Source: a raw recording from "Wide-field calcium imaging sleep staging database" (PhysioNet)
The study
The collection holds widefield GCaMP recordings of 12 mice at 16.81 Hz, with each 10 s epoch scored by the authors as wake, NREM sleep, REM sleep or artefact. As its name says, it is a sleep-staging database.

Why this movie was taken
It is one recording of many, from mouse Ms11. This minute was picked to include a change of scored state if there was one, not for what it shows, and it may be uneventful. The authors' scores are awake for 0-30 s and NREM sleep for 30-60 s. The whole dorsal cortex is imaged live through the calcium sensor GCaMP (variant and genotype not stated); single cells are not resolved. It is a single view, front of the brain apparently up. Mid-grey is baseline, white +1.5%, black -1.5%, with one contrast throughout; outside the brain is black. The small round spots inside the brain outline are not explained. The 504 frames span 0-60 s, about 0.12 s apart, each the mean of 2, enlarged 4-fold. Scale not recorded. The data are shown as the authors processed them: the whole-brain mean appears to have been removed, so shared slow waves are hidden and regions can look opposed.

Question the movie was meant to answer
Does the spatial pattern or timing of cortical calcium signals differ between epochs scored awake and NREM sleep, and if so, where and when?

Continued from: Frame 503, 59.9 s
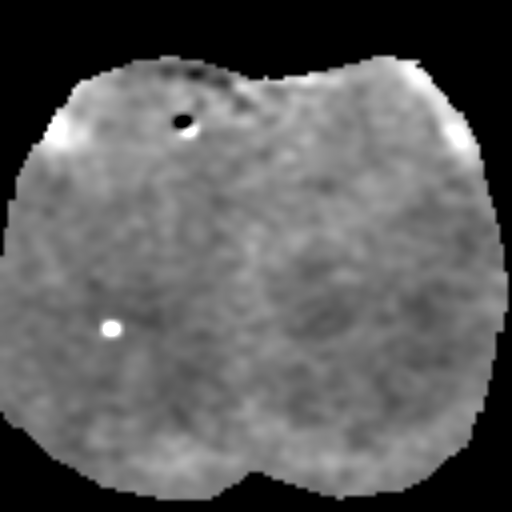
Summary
The dorsal cortex works as linked regional populations. Firing admits calcium, GCaMP brightens, and thalamic and callosal inputs can move areas together or in both hemispheres. Because the whole-brain mean was apparently removed, each area reports only its activity relative to the rest.

In the half-minute scored awake, cortex opposite the spotted hemisphere repeatedly fell in lateral somatosensory and compact, probably visual, areas while medial cortex rose (4.4, 7.4, 13.6, 23.9 s). Posterior cortex fell on both sides at 12.9 s, and rose on both sides around a narrow, low midline at 18.4 to 19.7 s. The joint low was rebuilding by 28.7 s, before the score changed.

In NREM-scored time, posterior cortex swung faster and more strongly on both sides for about 15 s, with brief joint lows at 32.0, 32.5 and 32.9 s and a two-sided visual flare at 42.1 s. Visual cortex partly uncoupled from the somatosensory low (34.8, 42.5 s). Lateral cortex then stayed high from about 50.6 to 56 s, posterior cortex joined it at 53.9 s, and the pattern reversed by 57.0 s. The minute ended with weak contrast and frontolateral flares, possibly orofacial activity or edge effects.

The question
The movie answers this in part: timing differs more than place. The spatial patterns overlap. The deep visual and lateral low occurs in wake (13.6, 23.9 s) and straddles the boundary, and a two-sided parietal-visual high around a low midline occurs in both states (19, 37.3, 53.9 s). In timing, two-sided posterior fluctuations at 0.5 to 4 Hz were about 1.6 times larger at 30 to 45 s than in wake, with frontal cortex moving oppositely, then fell back to wake levels for the last 15 s. Front-back opposition in this band also appears under anaesthesia in mice, where slow waves travel from front to back [PMC5648115], so slow-wave activity is a plausible source. The rise is not a general signature: three other recordings of this mouse show no consistent increase in their 10 s NREM epochs, and in two other mice it appears in some NREM epochs only or overlaps wake. One transition, 10 s scores and mean removal limit the comparison.

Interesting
1. The compact visual site opposite the spots is repeatedly low (9.3, 14.6, 30.3 s) but high at 55.6 s, and slow fluctuations there exceed the mirror site two- to threefold in this and three other recordings of the same mouse. It may be a local population with its own input, or tissue with unusual blood-flow signal. Recurrence is firm, cause unknown. Retinotopic mapping with haemoglobin-corrected imaging or local electrodes would test it.

2. Lateral somatosensory fluctuations are two to four times larger opposite the spotted hemisphere, again in all four recordings. Such a stable asymmetry points to uneven expression, optics or whatever made the spots more than to momentary sensory drive. A calcium-independent reference signal would help.

3. The anterior midline belongs to a branching midline outline, probably a venous sinus. Its slow swings run opposite to parietal cortex about half a second later (correlation about -0.7 here and in one other recording, -0.6 in another, weaker in the third). Blood volume may thus shape part of the regional imbalance; in other work it oscillates more in both hemispheres during NREM [PMC7758068]. I am fairly sure of the link, unsure of its cause. Simultaneous haemoglobin imaging would separate the two.

4. Frontolateral margins flare (22.5 s; 57.4 s to the end), perhaps from orofacial movement or brief arousal, but anterior midline changes accompany them, so my confidence is low. The spots switch in single frames (6.8, 25.3, 45.3 s) with no cortical jump and cannot settle whether the brain moved. Face video and jaw-muscle EMG would.

